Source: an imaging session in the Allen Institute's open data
# Two motor cortex cells answer the reward, and one of them comes to answer sooner

A thirsty mouse was asked to earn water with the activity of one cell in its motor cortex. That cell turned out to be most active after the water had arrived, when its activity could earn nothing. The mouse also seemed to get worse at the task, slipping from 94% success to 50% in half an hour, largely because the cell's fluorescence was fading beneath a fixed threshold.

The clearest change happened in a second cell, which had no control over the spout. At first it switched on unreliably, about two seconds after a drop, as the mouse finished drinking. By the end it answered nearly every drop, typically in under a second, and its average response peaked twice as high. These are two cells in one mouse, so they show what such cells can do and say nothing about how common it is.

## The circuit and the task

The upper layers of motor cortex combine sensory and frontal input and pass it to the deeper neurons that command movement. They also carry news of how an action turned out. In mice reaching for food, some layer 2/3 pyramidal neurons report success and others failure (Levy and colleagues, 2020, as summarised by Lee and colleagues, eLife, 2022).

A brain-computer interface lets the experimenter decide which neuron counts. Here a tone opened each trial. Whenever the brightness of the chosen cell, the conditioned cell, exceeded a threshold, a motor stepped a water spout toward the mouse. If the spout covered 7 mm within ten seconds, a lick released water. Mice typically learn this within minutes, and the conditioned cell roughly doubles its response by the fortieth trial (Daie and colleagues, bioRxiv, 2026).

This mouse, a female of four and a half months, completed 187 trials in 34 minutes and earned 141 rewards. Primary motor cortex was imaged about 125 micrometres deep, at 19 frames per second. Of 19 monitored patches, only the two largest, 44 and 109 square micrometres, showed frequent calcium signals.

The mouse carried the red calcium indicator jRGECO1a in cortical neurons. It also allowed genetic access to noradrenaline neurons and had received a virus aimed at their home, the locus coeruleus. The records do not say which colour was monitored, and the listed laser wavelength better suits a green indicator. I treat the two active patches as cortical neurons, probably pyramidal cells at the top of layer 2/3, but cannot exclude that they were pieces of dendrite or axon.

Activity below is brightness above a cell's own slowly changing resting level, in percent. Differences are in percentage points, and quarters of the session hold 46 or 47 trials each.

## What the two cells did

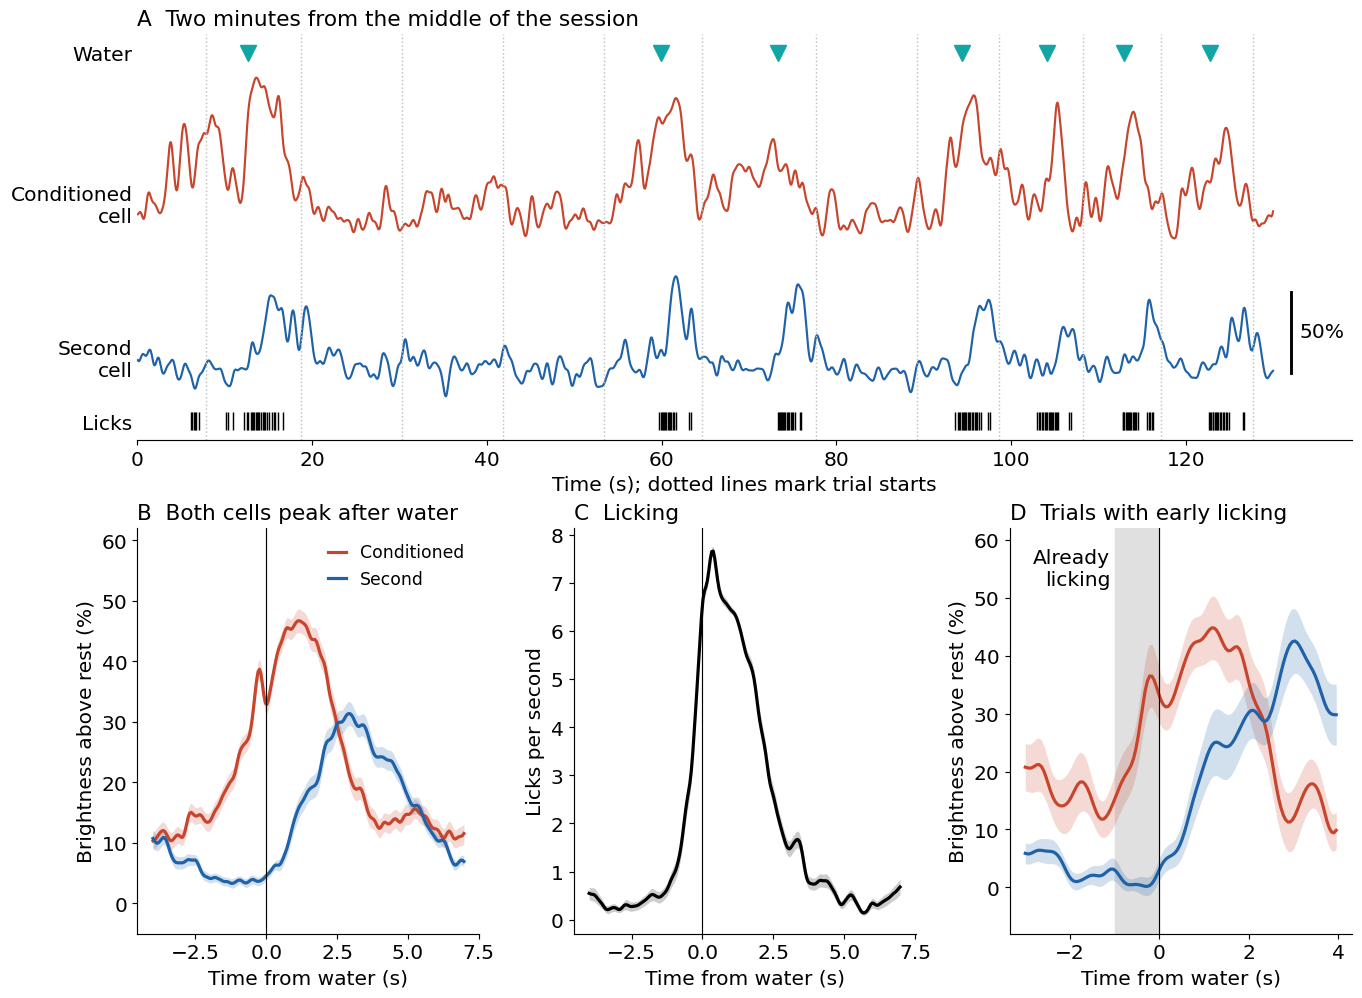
**1. The conditioned cell peaked after the reward it had earned.** It rose over the two seconds before the spout arrived, as the task requires, averaging 30% above rest in the last second. Then it climbed further, to a plateau of 45% between half a second and two seconds after water, with its peak at 1.2 seconds (panel B). Randomly shifted reward times gave 19%, and never more than 23% in 2,000 tries. The plateau exceeded the rise that earned it on 106 of 141 rewards, although that gap had closed by the last quarter. It was more than the tail of a winning burst, since it reached 40% even after the weakest third of rises, which averaged 16%.

Most of the cell's output was therefore useless for the task. The four seconds after water held 59% of all its above-threshold signal, while the periods in which it could move the spout held 22%. Because a new trial waited for the cell to quieten, the plateau delayed the next trial after 80% of rewards.

The cell probably belongs to the machinery of drinking. Its time course resembled that of licking (panel C), and it fell to half its plateau about half a second after the licking stopped. Licks and reward times predicted its activity about equally well, explaining 26% and 25% of the variance. Yet tongue movement alone seems insufficient. Fourteen bouts of licking without water raised the cell by only 2 ± 5 points (mean and standard error), against 19 ± 2 for rewarded bouts, although the dry bouts were shorter and started from a higher level. My guess is that it receives a mixture of mouth-related motor drive and sensory feedback from water, and that its earlier rise reflects preparing to drink.

**2. The second cell followed water rather than licking.** It stayed near rest while the spout approached, then peaked 2.9 seconds after the drop, some 1.7 seconds behind the conditioned cell. Its response over the four seconds after water averaged 19 ± 2 points. After dry licking it was 0 ± 2. After failed trials it was 0 ± 1, a weaker test because the next trial began only 1.5 seconds later.

On 18 trials the mouse began licking more than a second early (panel D). In the last second before water the tongue was already striking the spout five times a second, and the cell sat at 1% above rest. It averaged 22% between half a second and two seconds after the drop. At a given stage of the session, an earlier start to licking did not bring the response forward.

Its activity came in long episodes. There were 179, with a median duration of 2.2 seconds and a median peak of 45%. Of these, 76% began within five seconds after a reward, a window covering 35% of the session, but some arose mid-trial without water. In this family of mouse lines the indicator decays by half in 110 to 180 milliseconds, as measured in visual cortex (Dana and colleagues, PLoS One, 2018). Episodes this long therefore suggest sustained firing. The cell resembles the success-reporting neurons known from reaching, although those tracked the movement's success rather than the food. Taste, swallowing or a relaxed posture after drinking could produce the same pattern, and no free or withheld rewards were given to separate these.

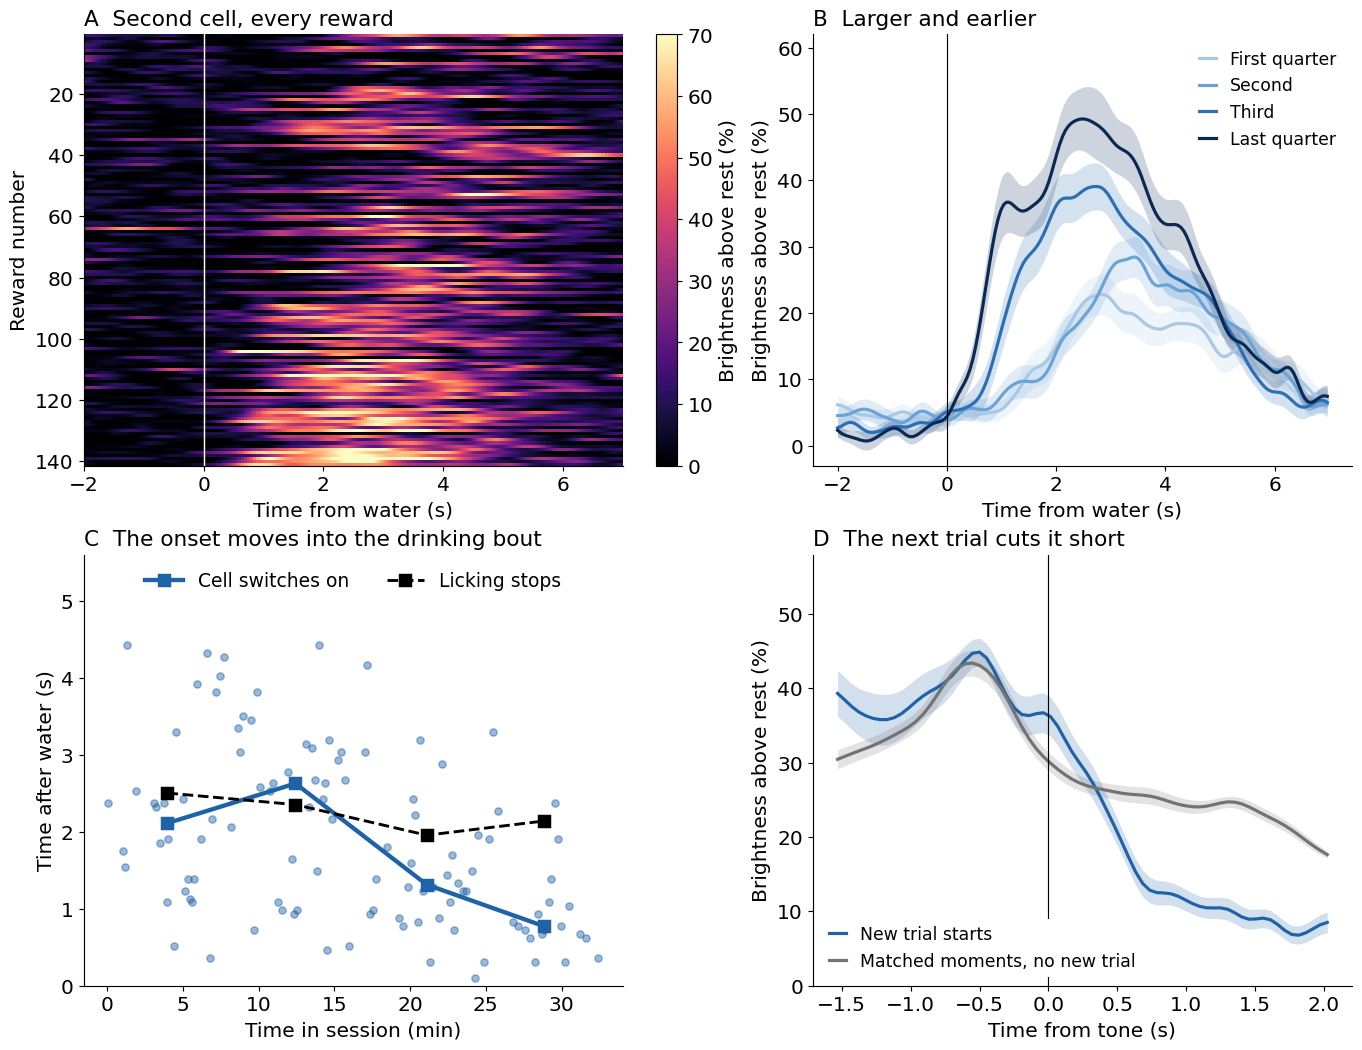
**3. The second cell's response grew and moved more than a second earlier.** It averaged 10, 12, 27 and 38 points in the four quarters (panels A and B). The rank correlation with time was 0.55 across single rewards and 0.84 across blocks of ten. The share of rewards that drew a clear response, at least 25% above rest for 0.4 seconds, rose from 64% to 96%. The peaks of those clear responses grew by less than a third, so much of the gain came from answering more often and sooner.

The median onset in the four quarters was 2.1, 2.6, 1.3 and 0.8 seconds after water. A larger signal crosses any fixed level sooner, but the shift remained when each response was timed at half its own peak. Drinking changed much less. The lick rate eased from 6.5 to 6.1 per second, and the end of the bout moved from 2.5 to 2.1 seconds. A cell that had switched on as drinking ended now switched on in the middle of it (panel C). Its resting brightness changed by only 4%.

Rewards became scarcer over the same period, falling from 5.3 to 2.6 per minute, so surprise is an obvious explanation. Yet once time in the session was allowed for, the response did not depend on how long the mouse had waited since its last drink (correlation −0.01), nor reliably on whether it had just failed. Rewards that directly followed another success also showed the growth, from 11 to 31 points. The first two seconds of the response were, however, somewhat larger when few of the last ten trials had succeeded (correlation with success −0.24), a hint that a slower expectation matters.

The growth survived separate allowances for licking, for drift of the imaged plane and for recent success, with correlations of 0.39 to 0.50. With all of these allowed for together it fell to 0.15 and was no longer significant. Too many things changed in step for one session to identify the cause.

One possibility is that the cell's reward-related inputs strengthened. Over days of training, reward responses emerge in sensory cortex (Lacefield and colleagues, Cell Reports, 2019), although in motor cortex pyramidal cells instead habituated to water during classical conditioning (Lee and colleagues, 2022). Another is that a slow change in thirst or reward expectation brought the cell closer to firing, so that the same input recruited it sooner. Curiously, its activity averaged over all time stayed between 10% and 12% in every quarter. It concentrated about the same total activity on fewer rewards.

**4. The start of the next trial cut the second cell short.** On 49 occasions the cell was still active as the spout withdrew and the tone sounded. It dropped from 43% above rest just beforehand to 11% one second after the tone (panel D). At moments matched for activity and time since water, but with no new trial, it was still at 24%. The difference was highly reliable (p < 0.000001) and survived allowance for tissue movement.

The cell thus marks an interval that opens with water and closes, at the latest, when work resumes. Local inhibitory neurons recruited by the new trial could end it, as could the loss of an input that signals a pause. The tone followed the spout's withdrawal by only 0.2 seconds, so either could be the trigger. In this cell, at least, little trace of the last success lasted into the next attempt.

## Why the mouse seemed to get worse

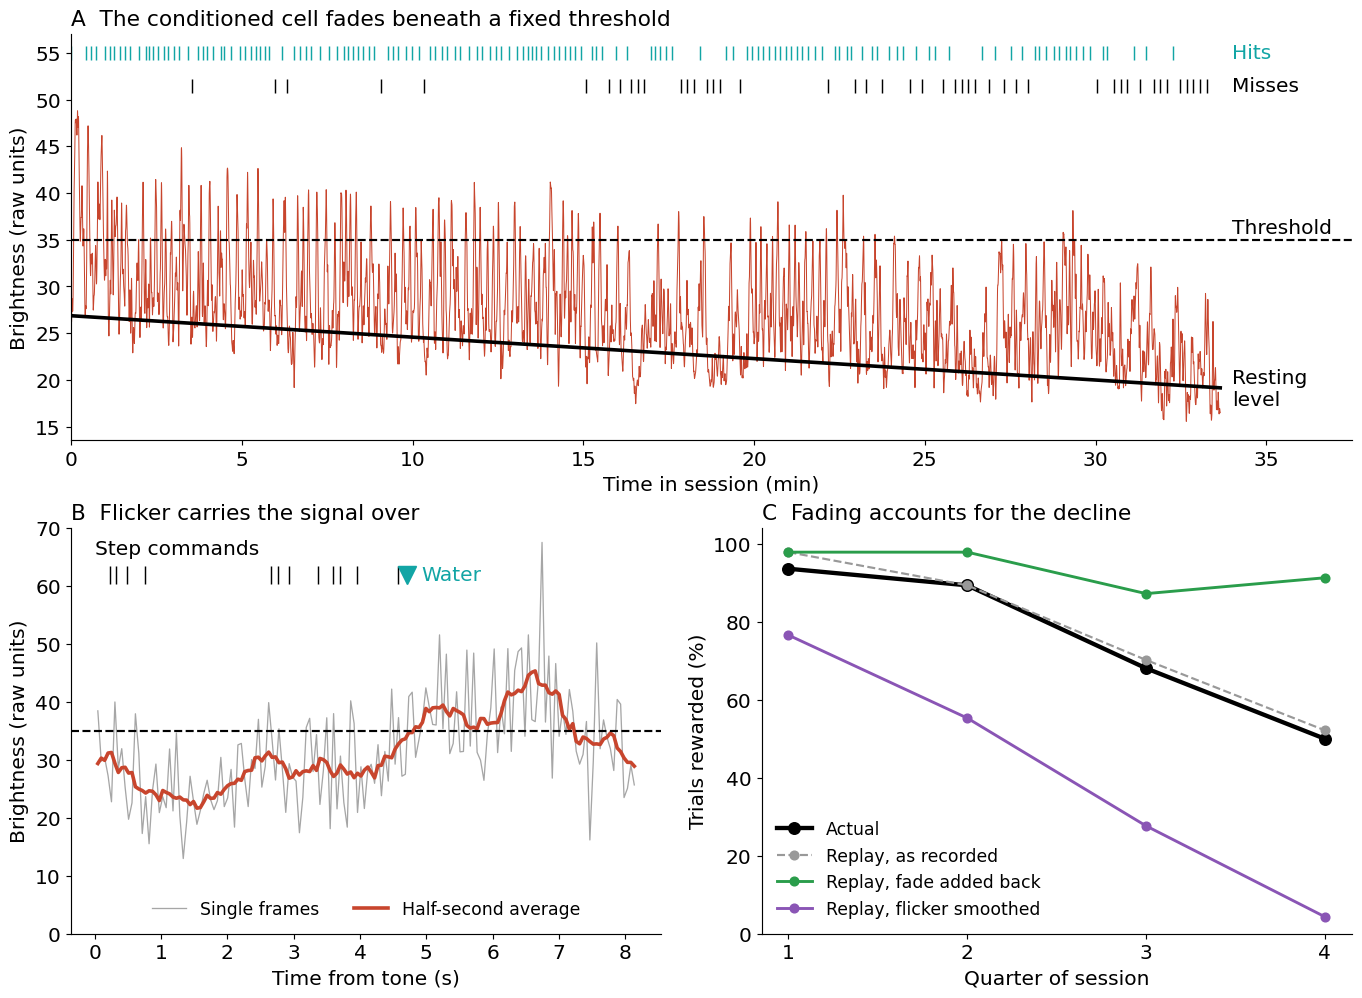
**5. The conditioned cell faded beneath its threshold.** Success in the four quarters was 94%, 89%, 68% and 50%, and the median time to bring in the spout on successful trials lengthened from 3.1 to 6.0 seconds. This looks like a mouse losing interest. But she collected all 141 available rewards, with a median delay of 0.09 seconds after the spout arrived, and was as quick at the end as at the start.

The conditioned cell's resting brightness fell by 29% while the threshold stayed put (panel A). Reaching threshold took a rise of 35% in the first quarter and 72% in the last.

Replaying the recorded signal through an approximation of the spout's control rule reproduced the outcome of 181 of 187 trials, and the arrival times to a median of 0.2 seconds. No other patch came close to predicting the motor's commands. Adding back the lost resting brightness turned 34 of the 46 failures into successes and lifted the last quarter to 91% (panel C). A replay cannot show how the mouse would have reacted, but it shows that the fade is large enough to explain the decline.

The fade was probably optical. The drinking plateau shrank roughly in proportion to the resting level, staying between 40% and 47% above it, as expected if the whole signal was being scaled down. Bleaching alone is an unlikely cause, since the second cell barely dimmed and most other patches brightened. A shift out of focus fits better, as the cell dimmed at each of five apparent readjustments of the imaging depth. A real decline in its background firing cannot be excluded.

**6. Measurement noise did much of the steering.** The conditioned cell was dim, and its brightness flickered from frame to frame by about 6 units, probably because so few photons were collected. The gap between rest and threshold was only 8 units at the start and 16 at the end. The spout responded to single frames and never stepped backward during a trial, so every upward flicker past the threshold counted.

Of the drive that moved the spout, 83% came at moments when the cell's half-second average was below threshold (panel B shows one trial). Smoothing the signal over a quarter of a second cut the replayed successes from 145 to 77. Flicker around the resting level alone won roughly 60% of first-quarter trials and virtually none in the second half, though the early figure falls to about 20% if true rest was one unit lower.

Real activity did matter, because it raised the odds that a flicker would cross. Flicker alone needed over seven seconds to win an early trial, against three for the real signal. Early on, then, activity may have decided how soon water came more than whether it came. My guess is that this weakened the teaching signal just when mice usually learn fastest.

**7. The conditioned cell did not learn to answer the tone.** By one common measure it improved: its activity in the second before reward rose from 23% to 39% between the first and last quarters. But a fading cell must be relatively more active to succeed at all, so the rewarded trials were bound to show this.

Across all trials, its activity while the spout could move rose from 8% to 16%. Its activity just before the tone also rose from 8% to 16%. The difference between the period shortly after the tone and the period before it averaged 0.2 points, and did not grow. The only prompt response was a blip of about 9 points as the spout withdrew, which coincided with a jolt of the tissue. Averaged over all time, activity in the four quarters was 20%, 20%, 18% and 20%.

The mouse may have raised the cell's background firing between rewards, partly offsetting the fade. That would be learning too, and in other mice local activity before the tone rises as performance improves (Daie and colleagues, 2026). Alternatively, the rule that waited for quiet before each trial simply let more activity through as the cell dimmed. The rapid gain seen in other mice was not evident: activity while the spout could move showed no trend over the first 40 trials, when success was already above 90%.

## What moved with the brain

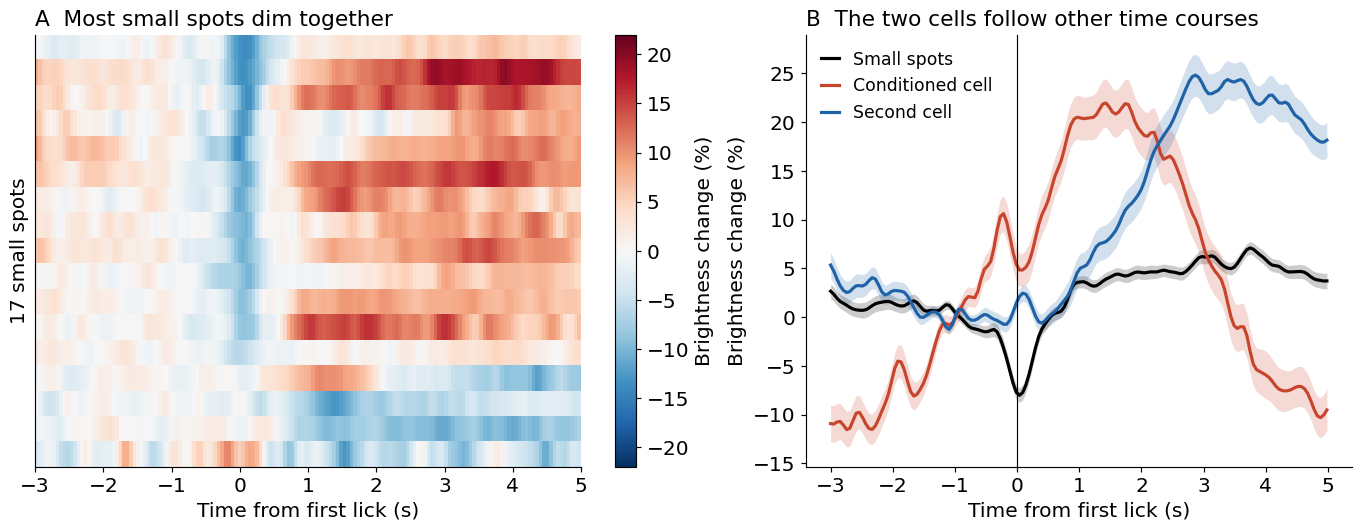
**8. The other 17 patches mostly reported movement.** They were tiny, 3 to 21 square micrometres, and only two showed more than a few isolated flashes. Thirteen dimmed together by 6 to 13% at the first lick of a rewarded bout, which could pass for a wave of inhibition. However, the dip was over in about half a second, similar dips followed the spout's withdrawal and its single steps, and the patches' shared signal tracked the microscope's estimate of brain displacement (correlation about 0.35). The tissue shifted sideways by roughly half a micrometre around each reward, which matters for so small a target. The indicator is known to collect in lysosomes in these mice (Dana and colleagues, 2018), and my guess is that many of the patches were such bright, inert specks.

After the dip, the same thirteen brightened by 2 to 14% until the next trial began, while three others dimmed (panel A), probably because the tissue settled in a slightly different position. This slow change shares the second cell's timing, and removing everything the patches and measured displacement could predict reduced that cell's average response from 19 to 11 points. Movement may therefore contribute, but it cannot easily explain the growth, which remained, from 5 to 26 points. The patches' brightening neither grew over the session nor tracked the cell from reward to reward (correlation 0.05), and their sharpest dips changed it by only 1 point.

Patches and displacement together predicted just 9% of either cell's variance, and removing that part left the conditioned cell's extra rise after water intact. That cell did show a brief notch at the first lick, so its fine timing there is suspect. A shared background glow or a single wave of arousal is also a poor explanation, because the two cells were almost uncorrelated from moment to moment (0.08).

## What this suggests about the circuit

In this small piece of motor cortex, a drop of water was followed by a sequence lasting about five seconds. One cell was active through drinking, and another followed and stayed on until its activity ran down or the next trial began. The first kept a steady drinking plateau for half an hour, while the second changed its reliability, size and timing.

The cell that changed most clearly was one on which reward did not depend. Whether it was following the scarcity of reward could be tested by lowering the threshold late in a session to make water plentiful again. A cell that tracks scarcity should then return to its late, weak response, whereas one changed by experience or by satiety should keep answering early.

